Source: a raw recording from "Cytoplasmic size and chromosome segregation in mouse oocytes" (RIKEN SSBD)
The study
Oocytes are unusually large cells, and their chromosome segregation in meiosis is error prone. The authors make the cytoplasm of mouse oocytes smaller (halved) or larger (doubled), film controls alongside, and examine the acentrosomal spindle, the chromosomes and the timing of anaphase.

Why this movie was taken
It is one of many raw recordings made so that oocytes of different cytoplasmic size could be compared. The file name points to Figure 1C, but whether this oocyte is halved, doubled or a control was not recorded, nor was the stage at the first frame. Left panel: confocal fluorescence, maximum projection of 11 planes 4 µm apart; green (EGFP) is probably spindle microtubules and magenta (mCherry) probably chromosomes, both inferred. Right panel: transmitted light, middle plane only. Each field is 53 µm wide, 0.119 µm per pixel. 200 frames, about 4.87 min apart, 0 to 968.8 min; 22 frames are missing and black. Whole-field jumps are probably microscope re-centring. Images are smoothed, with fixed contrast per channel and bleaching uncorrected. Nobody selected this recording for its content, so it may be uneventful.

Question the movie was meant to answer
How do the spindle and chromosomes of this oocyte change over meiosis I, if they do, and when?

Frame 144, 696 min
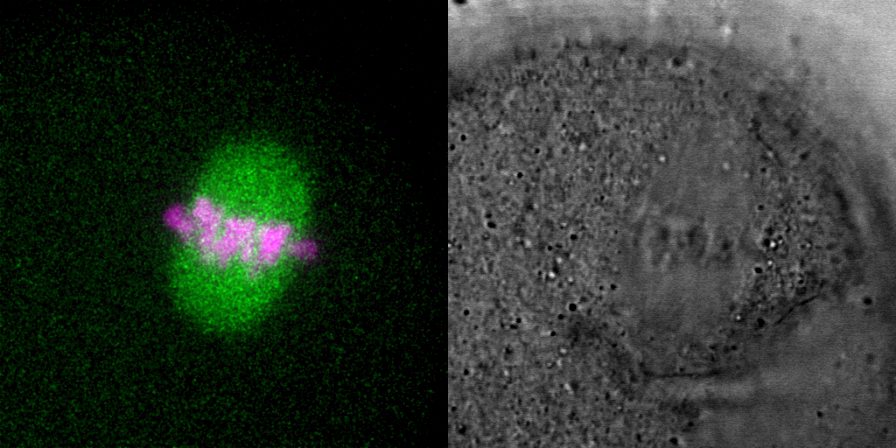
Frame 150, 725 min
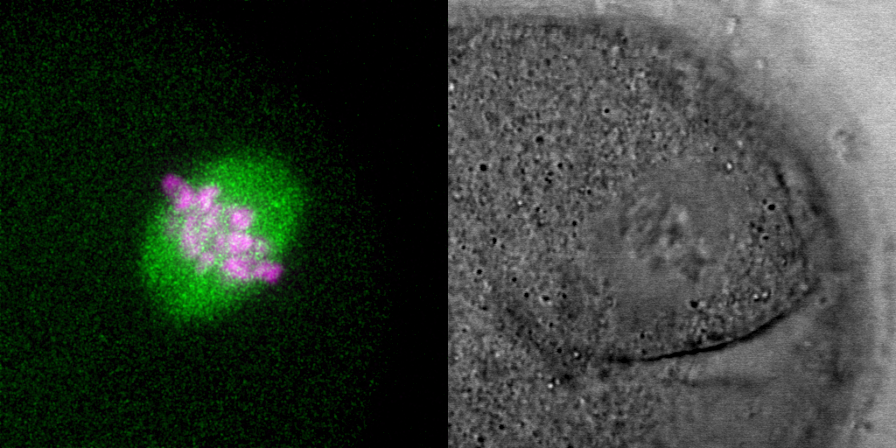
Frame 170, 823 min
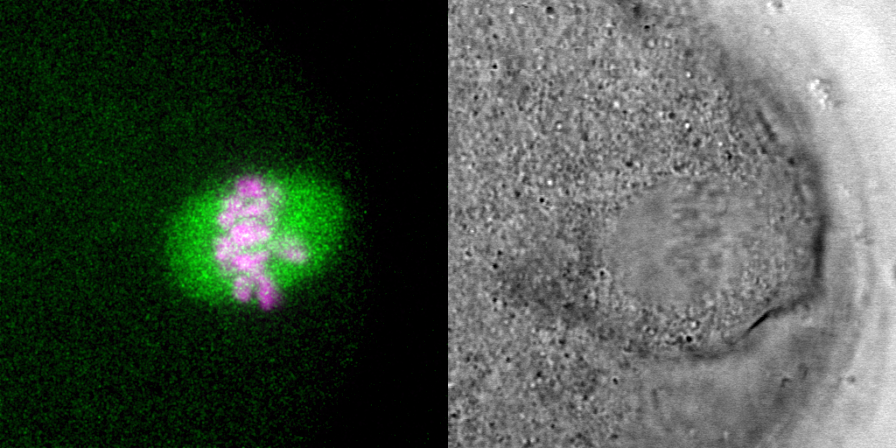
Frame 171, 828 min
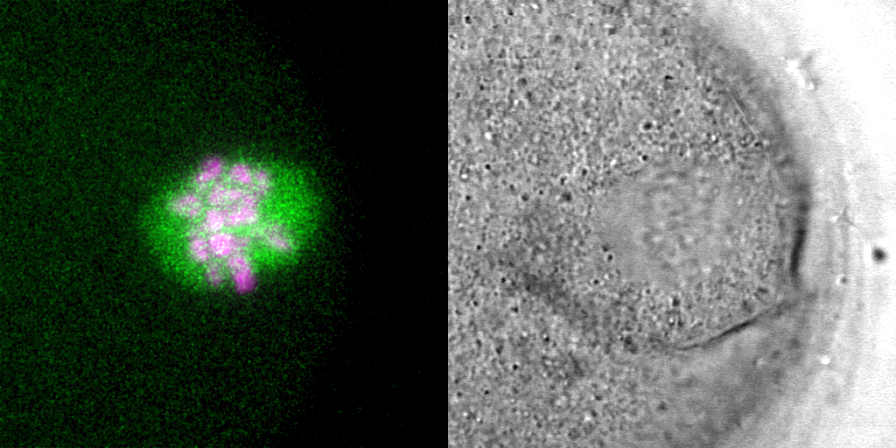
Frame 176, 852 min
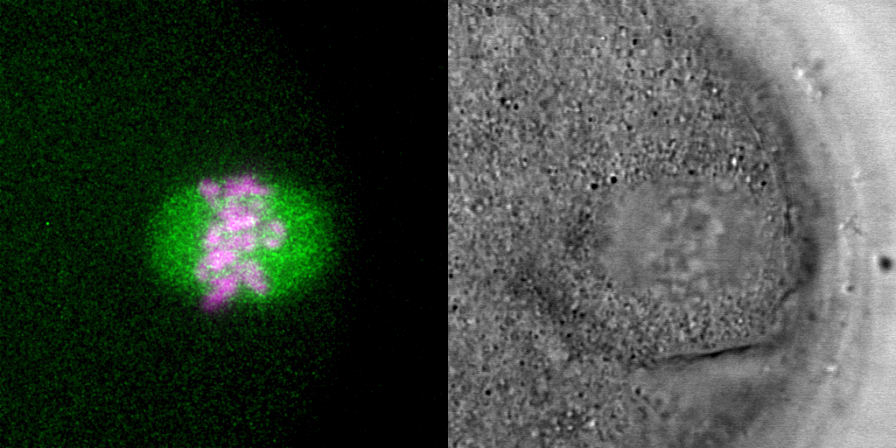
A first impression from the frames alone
The spindle turns mostly in one direction through nearly half a turn and passes a cortex-facing position without being captured. Seen: between about 662 and 969 min the long axis swings mainly in one sense, with short reversals around 725-745 and 774-798 min. By eye the net turn approaches 150-170 degrees, more than the 130 degrees counted from 745 min. Around 823-857 min one pole points straight at the nearby surface, and the spindle then keeps turning. The chromosome belt turns with it while the outline changes much less. Established: mouse meiotic spindles lack strong astral microtubules, and actin drives their migration. Inference: a persistent cytoplasmic vortex or asymmetric actin push inside the lobe could rotate a spindle that is never anchored. This differs from random rocking and could itself disturb projected alignment.

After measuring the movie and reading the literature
Undivided egg-cell spindle slowly turns nearly half around
In 1 of 4 filmed mouse egg cells, one that had not divided by the end of filming, the chromosome-separating spindle turned mostly one way by about 150 degrees as seen in projection over five hours while the bulge around it stayed put, but chance wandering is not ruled out and the cause cannot be told from this film.

What could not be tested comes first. The projection hides the true 3D axis, granules cannot be followed at this frame interval, and actin is unlabelled. Whether the turn beats random wandering is borderline. So the turn is seen, and its cause is not.

Mouse meiosis I spindles are described as moving straight and pole-first to the cortex; PMC8077531 says they do not rotate in metaphase. In this oocyte the nucleus breaks down by about 331 min and a bipolar spindle forms. No anaphase or polar body is seen by 969 min. A lobe bounded by a deep fold lies around the spindle.

The turn is there. Spindle axis and chromosome belt, measured separately, follow one course (r = 0.99). From 662 to 969 min the axis turns clockwise by 146 to 167 degrees in projection, with the reported reversal at 725-745 min. Projection inflates this. The spindle image shortens, consistent with tilt growing from about 14 to 40 degrees, so the 3D change is nearer 63 to 117 degrees, and 'facing the cortex' holds in projection only.

Is it directional? In the reader's window p is 0.01 to 0.04. Allowing for choice of window, it is 0.026-0.056 for the axis but 0.09-0.13 for the belt. With step sizes from three siblings, a net of 146 degrees ranges from almost impossible (L18) to fairly ordinary (L26, p 0.09-0.18). Sustained torque and wandering are about equally likely.

Is it the cell rolling? The zona and debris do not turn in 36 usable frame pairs. The fold's direction stays within -4 to +20 degrees in 11 averaged windows while the spindle passes from 97 to -55 degrees; an imposed 20 degree turn shifts the same measure by 11-18 degrees. A cruder polar correlation disagreed at low correlation and failed its controls. In-plane rolling is unlikely; out-of-plane rolling and inner slip stay open.

A vortex cannot be judged. Matching granules between neighbouring frames is no better than between distant ones, although the code recovers an imposed 6 degree turn.

Before division 0 of 3 other oocytes turn more than 88 degrees in an equal window, including one that also stays undivided. After division one spindle turns about 120 degrees, not significantly.

The source abstract does not mention rotation; the paper itself was not available. Known oocyte rotation belongs to anaphase II or is debated after anaphase I. What is left as new is one exception in one undivided oocyte, filmed long and of unknown treatment, worth a targeted look and not a mechanism.

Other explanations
1. Random rotational wandering: about 45%. For: window-corrected p of 0.026-0.056 (axis) and 0.09-0.13 (belt), and L26's step sizes give 146 deg with p 0.09-0.18. Against: siblings reach only 61-88 deg in equal windows, and L18's step sizes almost never give it.
2. Zona or dish rotation: excluded in the image plane.
3. Whole oocyte rolling inside a still zona: in-plane rolling by 150 deg is unlikely, as the fold keeps its direction. Out-of-plane rolling, or slip of inner cytoplasm under the cortex, not excluded; about 15-20%.
4. Projection: tilt exaggerates the angle and could turn a smaller 3D reorientation (63-117 deg) into about 150 deg. It cannot create the whole turn, as the aspect ratio stays at about 1.2 or more and the belt agrees.
5. Cytoplasmic vortex: untestable here. NCC around the spindle is 0.35-0.40 for real pairs and 0.34-0.38 for frames 8 apart, although the code recovers a synthetic -6 deg turn as -5.9. Not evidence of no flow.
6. Late damage from long filming, with spindle shortening: not excluded; if the spindle shortened, the tilt estimate is too high.

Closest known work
Nearest: PMC8077531 (opened at passages) states that the mouse meiosis I spindle "does not undergo oscillatory movements or rotation during metaphase" and migrates straight along its long axis. Same cell and stage; what is left as new is one undivided oocyte with a large slow turn, an exception and not a refutation.
PMC8448345 (opened, passages): spindle rotation in mouse oocytes, RhoA and Cdc42; same cell, but anaphase II after activation, parallel to perpendicular. It measures streaming by PIV.
PMC6168559 (opened, passages): meiosis I; cites a report of 90 deg rotation after anaphase, and sees protrusion never before anaphase (20 of 20). Here lobe and turn exist without anaphase.
PMC4966953 (opened, passages): cytoplasmic streaming in meiosis II oocytes; no spindle rotation in the passages read.
PMC7125192 (opened, passages): misaligned chromosomes in soft oocytes; rotation not reported in the passages read.
PMC7253481 (opened, only the header returned): nothing found with the words searched.

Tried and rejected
Granule PIV with 40 and 32 px blocks: positive control passed, real pairs at noise level inside the cell; isolated sectors gave contradictory values, for example +3.5 deg per frame below at 85-110 px (n = 17) and -8.4 deg per frame inside the spindle (n = 69), so no vortex claim either way. Polar cross-correlation of the surroundings: exact on a synthetic 20 deg turn, but it returned +29 (for 20) and +9 deg (for 0) on pairs two frames apart, a spurious 89 deg jump, and -64 and -78 deg on direct long-gap comparisons at correlations of 0.24-0.27; discarded, replaced by the fold tangent. The fold's bearing, as opposed to its tangent, wanders between -48 and -99 deg without trend and is less reliable. Green cytoplasm outline gave no reliable cell centre. First sibling run repeated with stricter spindle choice; the 2014_1_31_L1 late window still picked a polar-body object once, and L26 late frames may mix two spindles, so that late result is not used.

